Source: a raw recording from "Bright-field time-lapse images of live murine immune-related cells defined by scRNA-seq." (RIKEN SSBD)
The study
The depositors filmed single live mouse cells without labels, then isolated each with an automated cell picker and profiled it by single-cell RNA sequencing, which gave its type. One set covers three cell lines (T cell, leukemia, hematopoietic progenitor); another covers primary CD4+ T, CD8+ T and B cells from blood.

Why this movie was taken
It is one of many recordings in a collection pairing label-free movies with sequencing-defined cell types; it was not chosen for a particular event. It shows one cell assigned to the T cell line, probably imaged in a mixture of the three lines (inferred from the file name). Greyscale bright field (Nikon Ti2-E, 20x), one focal plane; brightness is optical contrast and depends on focus, not a reporter. 30 frames, 1 min apart, 0 to 29 min. The field is 32 x 32 µm, enlarged 4x from 100 x 100 pixels (0.08 µm per pixel as shown), so fine detail is limited. Contrast is fixed; no frames were dropped or averaged. The crop appears re-centred on the cell in each frame, so travel cannot be measured. No treatment is recorded; medium, temperature and substrate are unknown.

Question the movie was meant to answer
What do the outline, size and internal bright-field texture of this cell look like, and do they change over 29 minutes?

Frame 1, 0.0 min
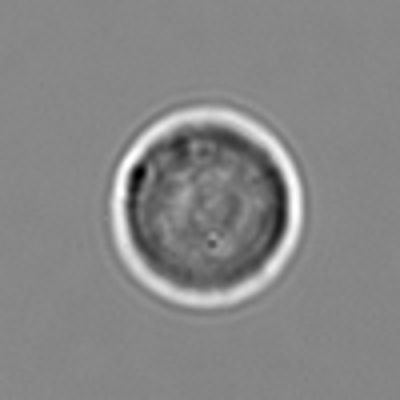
The system is a single mouse T-line cell, held round by its actomyosin cortex, a thin contractile meshwork under the plasma membrane that balances the pressure of the cytoplasm. In lymphoid cells generally, a large nucleus fills most of the volume, with mitochondria, vesicles and the centrosome squeezed into a thin surrounding rim. When such cells adhere or receive chemokine signals, they polarize by pushing actin-rich protrusions forward and contracting a uropod behind. The recording asks whether this cell keeps its outline, size and internal texture over 29 minutes.

At present the cell is unpolarized and appears intact, with a smooth, nearly circular edge and no lamellipodium, uropod or blebs. It spans roughly 13–15 µm, depending on where within the refractive rim the membrane lies. That is about twice the width of a resting mouse T cell in other work and suits a growing, cycling line. The interior is finely mottled, probably from nucleus and overlying organelles, but no nuclear boundary can be traced with confidence. Dense spots near the cortex on one side and a small granule in the opposite half could be vesicles, lipid droplets or organelle clusters. Roundness alone fits weak adhesion, but early mitosis remains possible; one frame cannot separate them.

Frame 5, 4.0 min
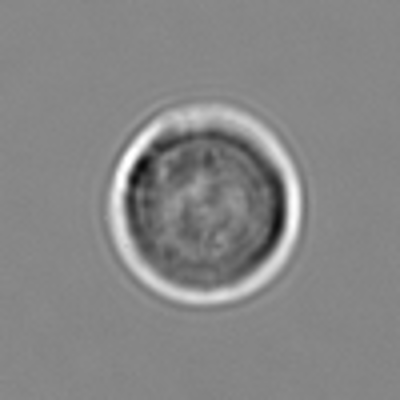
The cell keeps its round, unpolarized form and its diameter, while one sector of its edge changes appearance. By 4 min this sector carries a shallow, pale cap, with the dark inner margin displaced about 0.5 µm inward beneath it and a slight corner where the cap meets the dense cortical spots. A narrower version appeared at 1 min and was gone by 2 min. Both times the margin across the cell is also fainter than at 2 and 3 min, so a tilt or height change of the whole cell probably contributes and could be enough. A broad, low bleb remains possible: membrane lifts where the cortex weakens, organelle-poor cytoplasm fills the gap, and actomyosin reassembly pulls it back. The outer outline, however, bulges by no more than about 0.3 µm.

Inside, the small granule wanders by about 1–2 µm without a steady direction, suggesting a mobile organelle in fluid cytoplasm, although slight cell rotation would also move it. It loses contrast at 4 min, perhaps by leaving focus. A second granule is distinct in the other half at 3 min. The cortical dense spots stay on the same side and draw closer together. Nothing yet indicates division or migration.

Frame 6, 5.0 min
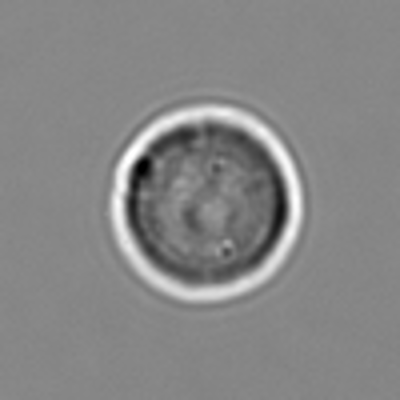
The cell loses its pale cap within a minute and regains a nearly even rim, so the surface change was short-lived. The dark inner margin moves outward by up to about 0.4 µm, while the outer edge draws in by about 0.3 µm at the cap's end nearer the dense cortical spots and hardly moves elsewhere. If this was a low bleb, a slight pull-back of the membrane and refilling with granular cytoplasm, as new cortex formed beneath it, could both have closed it. The margin across the cell and the interior granules sharpen at the same time, however, so a small roll of the cell or a focus change is at least as likely.

The granule in the opposite half is distinct again, about 0.6 µm from its place at 3 min, which supports loss of focus rather than disappearance. The second granule is also clear again on the other side of the cell, probably another vesicle or droplet. The cortical dense spots now appear as one compact body, through clustering or overlap. The cell remains round, with no sign of polarity or furrowing.

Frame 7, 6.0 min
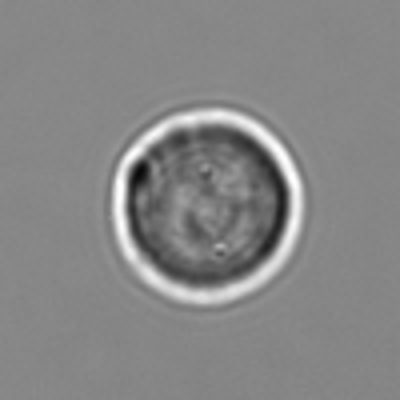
The cell again alters the sector of its edge beside the dense cortical body, while its diameter and overall roundness hold. The dark inner margin there thins and breaks into patches, and the outline flattens slightly, leaving a soft corner at the dense body. Returning to the site of the 1 and 4 min caps suggests a locally different cortex, perhaps weaker or intermittently contracting. Because the edge flattens rather than bulges, this frame weakens the bleb explanation given earlier; a slight tilt of an uneven cell remains possible.

Both small granules move the same way, toward the side bearing the dense body, by roughly 1 µm and 0.6 µm, whereas that body barely shifts. Their shared direction favours a small cell roll or bulk cytoplasmic flow over independent wandering. In a roll, granules near the midline would move sideways while a body at the rim would move mainly in depth. No furrow or stable polarity appears.

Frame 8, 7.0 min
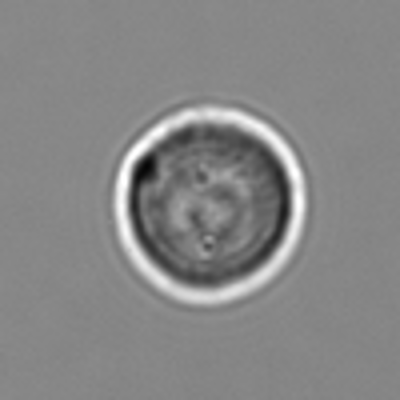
The cell holds its flattened sector for a second minute, so this edge change outlasts the pale cap, which was gone within a minute. The contour between the dense cortical body and the neighbouring margin stays nearly straight, and the corner at the body is slightly sharper. Locally higher cortical tension could produce this, as could a small flat facet turned into profile. The dense body looks broader and more angular, probably a cluster of organelles or droplets changing arrangement or viewing angle rather than growing within a minute.

Relative to the cell outline, both granules again shift toward the body's side, the farther one by about 1.2 µm and the nearer by about 0.6 µm, which still fits a slow roll or internal flow. They also come about 0.9 µm closer together, which excludes simple in-plane rotation; a roll through depth or independent organelle movement remains possible. Diameter holds, with no furrow or protrusion.

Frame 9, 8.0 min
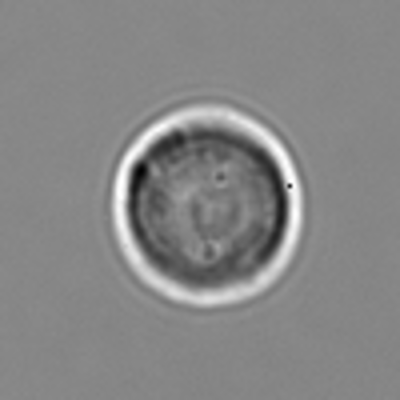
The cell stays round and unpolarized while its surface disturbance shifts along the cortex. The flattened sector beside the dense body softens, and a pale cap appears just beyond it, where the dark inner margin sits inward under an outer edge that rises by only about 0.3 µm. A low bleb could do this as cytoplasm lifts membrane off a weak cortex. The margin across the cell fades at the same moment, as it did with the earlier caps, which favours a slight tilt or height change. The dense body now hugs the rim and looks smaller, while a separate dark patch stands out at the cap's near end, probably because organelles regrouped or turned in depth.

Relative to the cell outline, the granule nearer the dense body reverses, moving about 1.7 µm away from that side; the other drifts only about 0.4 µm, mainly toward its nearest edge. This argues against the steady roll suggested earlier and favours irregular rocking or independent organelle movement. The pinpoint dark spot on the rim is too sharp to interpret as a vesicle. No furrow appears.

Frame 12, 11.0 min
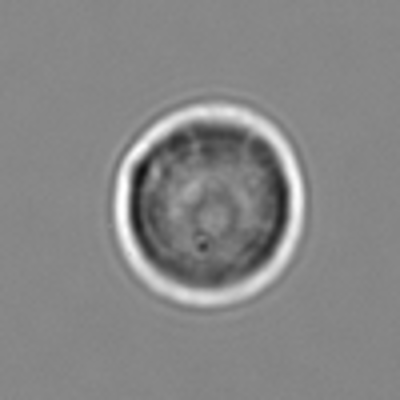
The cell's edge keeps fluctuating beside the dense body. The flattened sector returns by 9 min and persists to 11 min, with a distinct corner at the body. The neighbouring pale cap vanishes at 9, returns at 10 and is largely gone at 11 min, leaving small pale gaps in the inner margin. This pattern fits repeated local weakening and repair of the actomyosin cortex near a stiffer or more contractile patch, although slight rocking could also produce it. A soft corner on the opposite side at 9–10 min also disappears.

The dense body stays at the rim, so it is probably tethered to the cortex, and a large roll is unlikely. The nearer granule fades by 10 min and is lost at 11, probably by moving out of focus; the other sharpens and shifts about 0.7 µm by 10 min, then 0.4 µm, mainly inward. A faint central ring, about 3–4 µm across, becomes clearer and could be a nucleolus, a vacuole or an optical ring. Mean diameter holds, but at 11 min the outline is roughly 1 µm longer than wide, still too slight to call polarity. No furrow appears.

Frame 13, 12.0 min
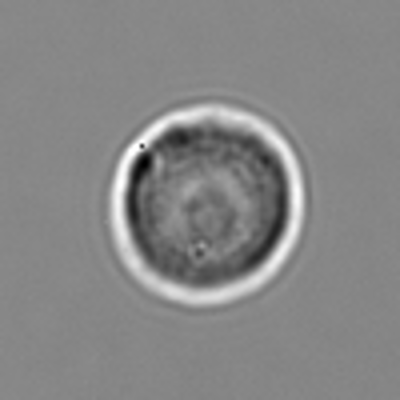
The cell lifts or tilts its edge again in the region beyond the dense cortical body, still without polarizing. A pale cap returns there, broader than the small gaps at 11 min. The dark inner margin sits up to about 0.3 µm farther inward, and a grey notch splits the cap into two shallow lobes. Two adjoining low blebs separated by a strip of cortex still gripping the membrane could look like this. The outer edge barely bulges, though, so tilt or defocus remains possible.

The dense body becomes darker and more compact and slides about 0.8 µm along the rim toward the cap, continuing a similar slide over the previous minute. Because it keeps its depth beneath the edge, a tether to a moving cortex, or a slow turn of the cell, fits better than a fixed anchor. The corner beside it softens. The remaining granule moves about 0.6 µm toward its nearest edge, and the other stays lost. The central ring keeps its place but is less even, with a darker spot on its border. Its persistence makes a real central structure, perhaps a nucleolus, somewhat more likely, but an optical ring is not excluded. Mean diameter is essentially unchanged, and no furrow appears.

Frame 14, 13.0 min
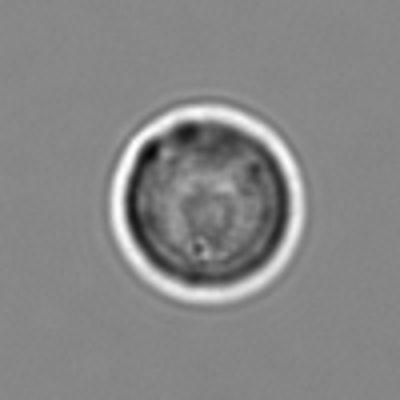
The cell restores a smooth, nearly circular margin within a minute. The double-lobed cap disappears, and the dark inner margin closes up beneath the edge at unchanged diameter. If the lobes were low blebs, cortex has probably reassembled beneath the lifted membrane. However, the margin also sharpens on the far side, where a fine concentric line appears inside it, so a slight focus or height change probably contributes to the recovery.

The dense cortical body and the neighbouring dark patch shift the same way along the rim, by about 0.9 and 0.6 µm, and the patch becomes more compact. The granule in the opposite half moves only about 0.4 µm, mainly inward, but its small sideways part is in the same rotational sense. A slow turn of the whole cell by a few degrees could therefore contribute, with local movement added, since the body turns through about twice the granule's angle. Local cortical flow carrying attached organelles is the main alternative; any tether is mobile rather than a fixed landmark.

The central ring becomes a broken, horseshoe-like outline, leaving its nucleolar identity uncertain. No furrow or polarity appears.

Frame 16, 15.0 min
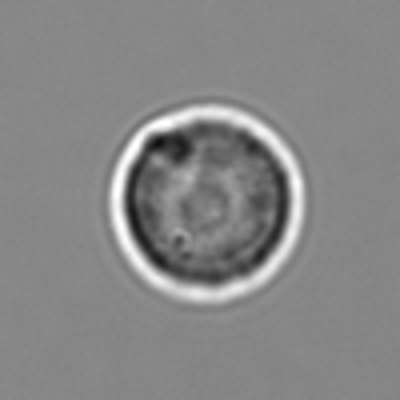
The cell gathers its two dense cortical structures together while the edge between them flattens, with a very shallow dent by 15 min. The dark patch leaves the rim and moves about 0.6 µm inward and toward the body in each minute, roughly 1.1 µm in all. The dense body slides about 1.1 µm along the rim toward it, so they nearly fuse into one profile. This continues the slide under way since 10 min, and the corner in the edge moves with the body. Local cortical flow or contraction could carry the body, draw in the edge and crowd the organelles beneath it, though a tilt could also make them overlap. The patch's departure weakens the earlier suggestion that it was cortically attached; the dense body remains at the rim.

The granule in the opposite half jumps about 1.4 µm sideways by 14 min, in the same rotational sense as the body, then slows, while a dark spot across the cell reaches the rim moving the other way. No single in-plane rotation fits all three, so local movements, perhaps on top of a slow turn, are likelier. Small irregularities also appear in the far margin, so surface unevenness is not confined to one site. The central ring breaks up at 14 min and re-forms at 15, so its identity stays open. Diameter holds, with no cleavage furrow or polarity.

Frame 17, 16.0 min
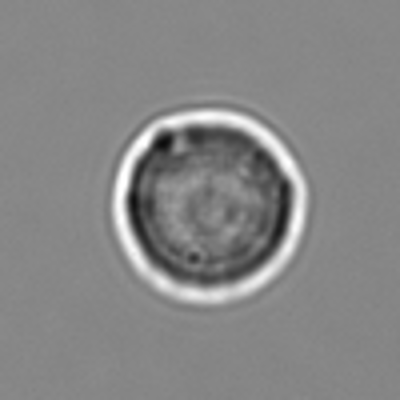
The cell's cortex relaxes at one site while a new irregularity forms at another, so the disturbance is not confined to the dense cortical body. The shallow dent at 15 min smooths out. About a third of the way around the rim, a sector flattens and ends in a blunt shoulder where the dark inner margin steps outward. Local cortical contraction beside a relaxed patch could produce this, as could a low bleb, although the shoulder barely extends past the earlier outline and tilt remains possible.

The near-fusion of the two dense structures does not last: a pale gap now borders the compact body, and a fainter patch lies at the rim beyond it. The patch may have moved back about 1.5 µm, but fading and replacement would look the same, so overlap now seems likelier than merger. The opposite granule is likewise either displaced about 1.5 µm toward the edge or lost from focus as its neighbour sharpens. Fine concentric lines inside the margin suggest some focus change. Diameter holds, with no cleavage furrow or sustained polarity.

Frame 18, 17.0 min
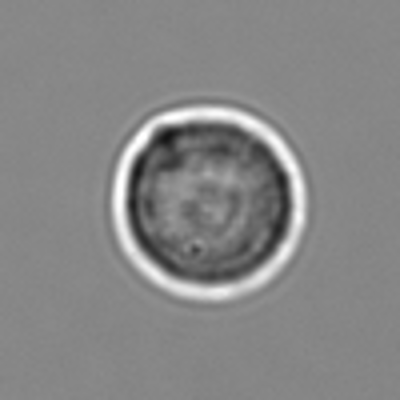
The cell's cortex evens out again on the side where the shoulder formed, so that irregularity lasted about a minute. The dark inner margin there becomes nearly continuous at an almost unchanged diameter, leaving only a faint angle. Relaxation of a local contraction or re-covering of a low bleb could do this, as could a slight tilt. The corner at the dense cortical body persists, which keeps this the most recurrent site of unevenness.

Beneath that corner, the pale gap closes and the body becomes less compact. A diffuse dark patch stands out about 2 µm farther inside, and another lies beneath the neighbouring rim. Either could be the earlier patch displaced, but organelles coming into focus fit as well, so identity cannot be followed. The opposite granule moves only about 0.3–0.4 µm inward relative to the outline. The central ring reappears as separate arcs and spots, which still does not establish a nucleolus. No furrow or polarity appears.

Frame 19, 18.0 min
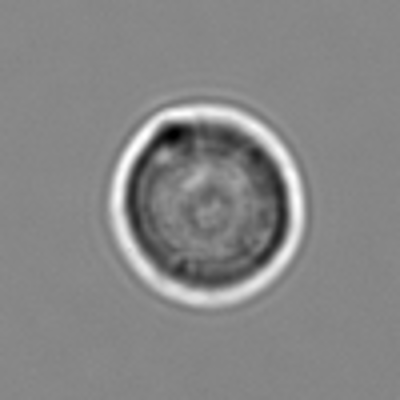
The cell re-compacts its dense cortical body, which has now slid a long way around the rim, still without polarizing. The body darkens and moves another 0.7 µm or so. Since 10 min it has travelled nearly 5 µm along the rim, about an eighth of the circumference, in the same direction every minute and at about 0.6 µm per minute. The blunt corner in the edge has travelled with it, so the corner belongs to the body, as a small local bulge over it or as its optical shadow on the rim, rather than to a fixed weak patch of cortex. Cortical flow carrying a tethered organelle cluster could do this. A slow turn of the cell may contribute, because the opposite granule moved in the same rotational sense until 15 min. The diffuse patch beneath the body disappears, by joining it or leaving focus.

The opposite granule moves about 1.5–2 µm, mostly outward, if it is the same one, and now lies near the margin. In-plane rotation alone does not fit that step; local transport or a roll through depth remains possible. Cell width holds, while the perpendicular axis lengthens by roughly 0.5 µm, too little to call elongation.

The central ring is more complete and roughly concentric with fine lines inside the margin. This favours an optical ring, weakening the 12 min case for a nucleolus. No furrow appears.

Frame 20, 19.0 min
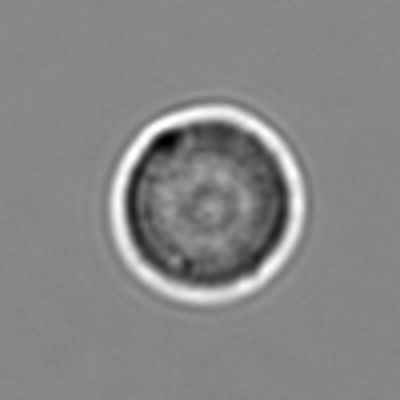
The cell relaxes the corner at its dense cortical body and develops a new irregularity almost directly across. The edge at the body becomes more rounded, while across the cell a short sector flattens and the dark inner margin forms a small step or shallow notch. Local actomyosin contraction there, or a low bleb beside it, could produce this, but slight tilt remains possible.

The body moves about 0.8 µm back along the rim, the first reversal after eight minutes of travel in one direction. The opposite granule moves roughly 0.8 µm, partly inward and partly in the same rotational sense as the body. A small in-plane rotation now fits both better than at 18 min, but the granule's pale flank switches sides, so defocus or local rearrangement also matters. A dark spot near the neighbouring margin fades, and the pale spot beneath the body disappears.

The central ring is fuller and nearly concentric with the cell, again favouring an optical origin. The slight lengthening at 18 min partly reverses. The irregularity is too local to be a cleavage furrow, and no polarity appears.

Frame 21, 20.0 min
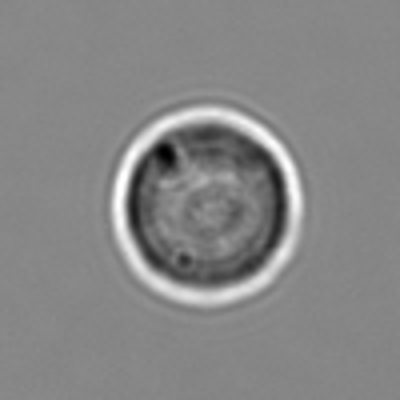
The cell smooths its outline while its dense body comes off the rim, so internal rearrangement continues without polarization. The body's centre moves about 0.9 µm, about equally inward and back along the rim, and now lies about 0.6 µm deeper than in any earlier frame. Its profile turns from lying along the rim to pointing into the cell, with its outer end still near the margin. The corner in the edge disappears at the same moment, further evidence that the corner was produced by the body pressing against, or optically overlapping, the edge. An organelle cluster pivoting on a cortical attachment could do this, as could a small roll; firm tethering along its whole length is less likely.

The opposite granule moves about 0.6 µm, also partly inward, and becomes a compact dark dot with a pale surround, probably through a focus change. It and the body now shift in opposite rotational senses, so the in-plane rotation suggested at 19 min does not continue.

The step across the cell has disappeared, consistent with cortical relaxation or tilt and not furrow ingression. Pale streaks appear inside the body, and the central ring becomes broader and less even. Diameter is essentially unchanged.

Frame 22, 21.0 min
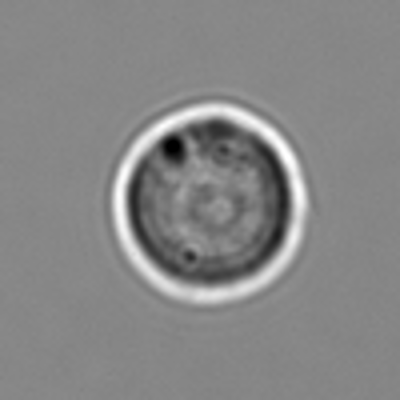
The cell reshapes its cortex again on the side bearing the dense body, still without polarizing. The nearby edge rises into a blunt apex between two nearly straight sectors, and dark material fills the space beneath it. Uneven actomyosin tension could flatten the flanks and leave cytoplasm in the corner, though a small tilt could bring the same profile into view. It lacks the pale gap of the earlier caps, so a low bleb is less favoured here. The apex lies about 4 µm along the edge from the body, so unlike the earlier corner it is not produced by the body itself. The edge across the cell becomes rounder.

The dense body returns to a compact, rounded profile just inside the rim, so its inward-pointing shape lasted about a minute. Two small dark spots, one with a faint ring, appear beneath the apex, probably vesicles or droplets entering focus and not newly made. The body shifts about 0.5 µm and the opposite granule about 0.2 µm in similar directions relative to the outline. That does not fit in-plane rotation but is small enough to reflect the altered outline. The central ring is tighter around a pale centre, its identity still open. Diameter changes little, and no furrow appears.

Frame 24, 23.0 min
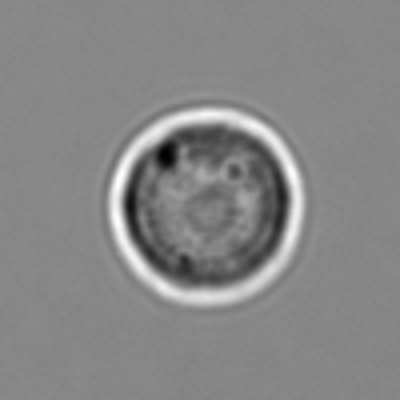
The cell relaxes one cortical irregularity and briefly forms others, still without polarizing. The blunt apex near the dense body rounds off by 22 min, when a small notch appears almost directly across from the body, roughly where the 19 min step lay. By 23 min this notch has smoothed and another sector, beyond the opposite granule, looks flatter. Minute-scale, local actomyosin contraction and relaxation fits, though slight rocking does too; the notch's reversal argues against a cleavage furrow.

The dense body stays just inside the rim, without the corner it carried while touching the edge; it shifts about 0.5 µm, partly inward, and lengthens slightly. One small dark spot with a pale surround now lies roughly 1.5 µm deeper. It may be either of the two spots seen at 21 min, moving inward or replaced in focus. The opposite granule blurs, then merges with the dark margin after moving only about 0.4 µm, so defocus is likely.

The central ring breaks up, then returns as a greyer, less pale-centred disc with sharper concentric lines, again favouring an optical origin. Diameter holds.

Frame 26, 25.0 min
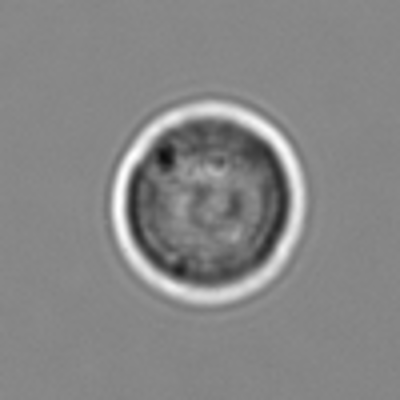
The cell's cortex concentrates its unevenness beside the dense body again, without sustained polarity. By 24 min slight corners appear on the opposite side, and by 25 min these have mostly smoothed. A small dent then forms in the edge next to the body, and beyond it the margin rises as a broad, shallow dome. Local actomyosin contraction at the dent, with cytoplasm pushing out a more relaxed sector, could produce this. The cell is only about 0.4 µm longer along that axis and slightly narrower across, so tilt remains possible.

The body moves about 0.5 µm along the rim, mainly in the second minute, and a thin grey gap now lies between it and the edge. The deeper spot travels about 1.5 µm toward the body by 24 min, while the body barely moves, then shifts outward and fades. This favours independent organelle movement or a roll through depth over in-plane rotation. The opposite granule moves about 0.9 µm, mostly outward, and is distinct again, supporting its earlier defocus. The central ring breaks into uneven arcs, and no cleavage furrow appears.

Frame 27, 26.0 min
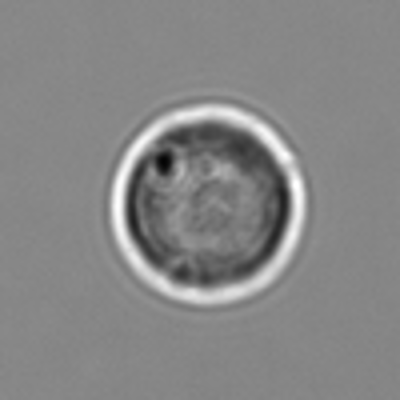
The cell relaxes the dent beside its dense body while small irregularities form elsewhere, so cortical activity again changes site within a minute without polarizing. The dome beyond the body loses about 0.2 µm of height, and its far flank straightens into a sharp little step about a quarter of the way around the rim. Dark, granular material thickens beneath that flank, and a slight notch appears beside the opposite granule. Local actomyosin contraction that crowds the cytoplasm beneath it could produce this; so could a small tilt. The steps are too small and scattered to be a cleavage furrow.

The dense body moves only about 0.3 µm, away from the dome and slightly deeper, and now lies about 1 µm inside the position it held at the rim. It becomes rounder and darker with fine rings around it, so a focus change probably explains its sharper look. The opposite granule shifts about 0.3 µm but blurs. These opposite contrast changes fit a slight roll or independent movement in depth. The central ring fades into a broad grey disc, its identity still unresolved.

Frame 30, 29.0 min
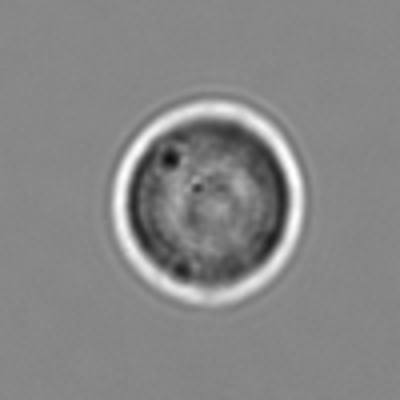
The cell ends the recording round and unpolarized, its edge still shifting locally. The step at 26 min has smoothed by 27 min. At 28 min the edge beside the dense body flattens into a corner again, and by 29 min it is even. The cell is roughly 0.5–1 µm longer than wide, no more than it was at 11 min and along much the same axis as in most of the movie, so this is not a new polarity or mitotic elongation.

The dense body rocks about 0.5–0.8 µm inward, outward and inward again, and ends about 1.3 µm deeper than its early position at the rim. The opposite granule slides about 1 µm along the rim by 27 min, pauses, and returns by 29 min. Their mismatched reversals fit organelles jostled locally, or rocking through depth, not steady rotation. A deeper spot turns from ring to bright to ring to dark, probably one refractile vesicle or droplet crossing focus, although its 1.5–2 µm jumps leave its identity uncertain.

Over 29 minutes, outline and size fluctuate only slightly while internal texture rearranges each minute. No furrow or sustained protrusion appears, which fits a weakly adherent, unpolarized cell, although early mitosis is not excluded.

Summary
The cell is a T-line lymphoid cell whose rounded form probably reflects tension in its actomyosin cortex balancing cytoplasmic pressure. For 29 minutes it stays unpolarized, about 13–15 µm across, with mean diameter varying by less than 3% and no sustained protrusion, uropod or cleavage furrow. Edge changes are mostly a few tenths of a micrometre. Pale caps come and go at 1, 4, 8, 10 and 12 min in one sector beyond a dense cortical body. The clearest, at 1, 4 and 8 min, coincide with fading of the margin across the cell, so tilt or height changes probably contribute; low blebs are not excluded. Other sites form a shoulder at 16 min and small steps or notches at 19, 22 and 26 min, most smoothing within one to three minutes.

The main sustained change is inside. From 10 to 18 min the dense body travels nearly 5 µm along the rim in one direction, about 0.6 µm per minute, carrying a small corner in the edge with it. It then reverses, and at 20 min it comes off the rim and the corner vanishes; it ends about 1.3 µm deeper. Granules move up to about 1.5 µm in most minutes, with reversals. The opposite granule shares the body's direction until 15 min, so slow rotation may contribute, but unequal steps also require cortical flow, local movement or rocking.

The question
The movie answers this partly. Outline and size are clear: the cell is nearly circular at 0, 8, 20 and 29 min, while 16 min shows its most obvious shoulder. Its length exceeds its width by at most about 1 µm, at 11 and 29 min, too little to indicate polarity. This stability is notable, because three other T-line cells in the collection become lobed or send out protrusions within minutes. Internal texture is finely mottled, with a dense peripheral body, a few granules and a variable central ring. Its arrangement changes, as the 0, 10, 18, 20 and 29 min frames show. What these structures are, and how much of the minute-to-minute change is real rearrangement, remains unresolved in one focal plane. Nuclear size, volume, travel and mitotic state cannot be determined.

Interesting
1. The dense body slides along the rim and then leaves it. It could be a lipid droplet, lysosome or organelle cluster carried by cortical flow, or the cell may slowly turn. The corner follows the body and is highest when the body lies closest to the edge, so it is probably a bulge over the body or its optical shadow. Confidence is high for the movement, low for identity and cause. Label lipid droplets, lysosomes, F-actin and myosin II, and track them in 3D before and after inhibiting myosin or depolymerizing microtubules.

2. The pale caps may be low blebs or tilt. Blebs in other cells grow within tens of seconds (PMC9337749), so one-minute sampling could miss their growth, but the accompanying change across the cell weakens that reading. Confidence is low for mechanism. Image membrane and cortex in 3D every few seconds; a bleb would be local, a tilt would move the whole cell.

3. The cell is rounder and steadier than other cells of its line. Weak adhesion, early mitosis or reduced cortical activity could each explain it. The central ring's concentricity with lines inside the margin at 18–19 min favours an optical origin, with moderate confidence, so it does not settle nuclear state. Take a focus series with DNA and nucleolar labels, and test viability and phospho-histone H3 afterwards.

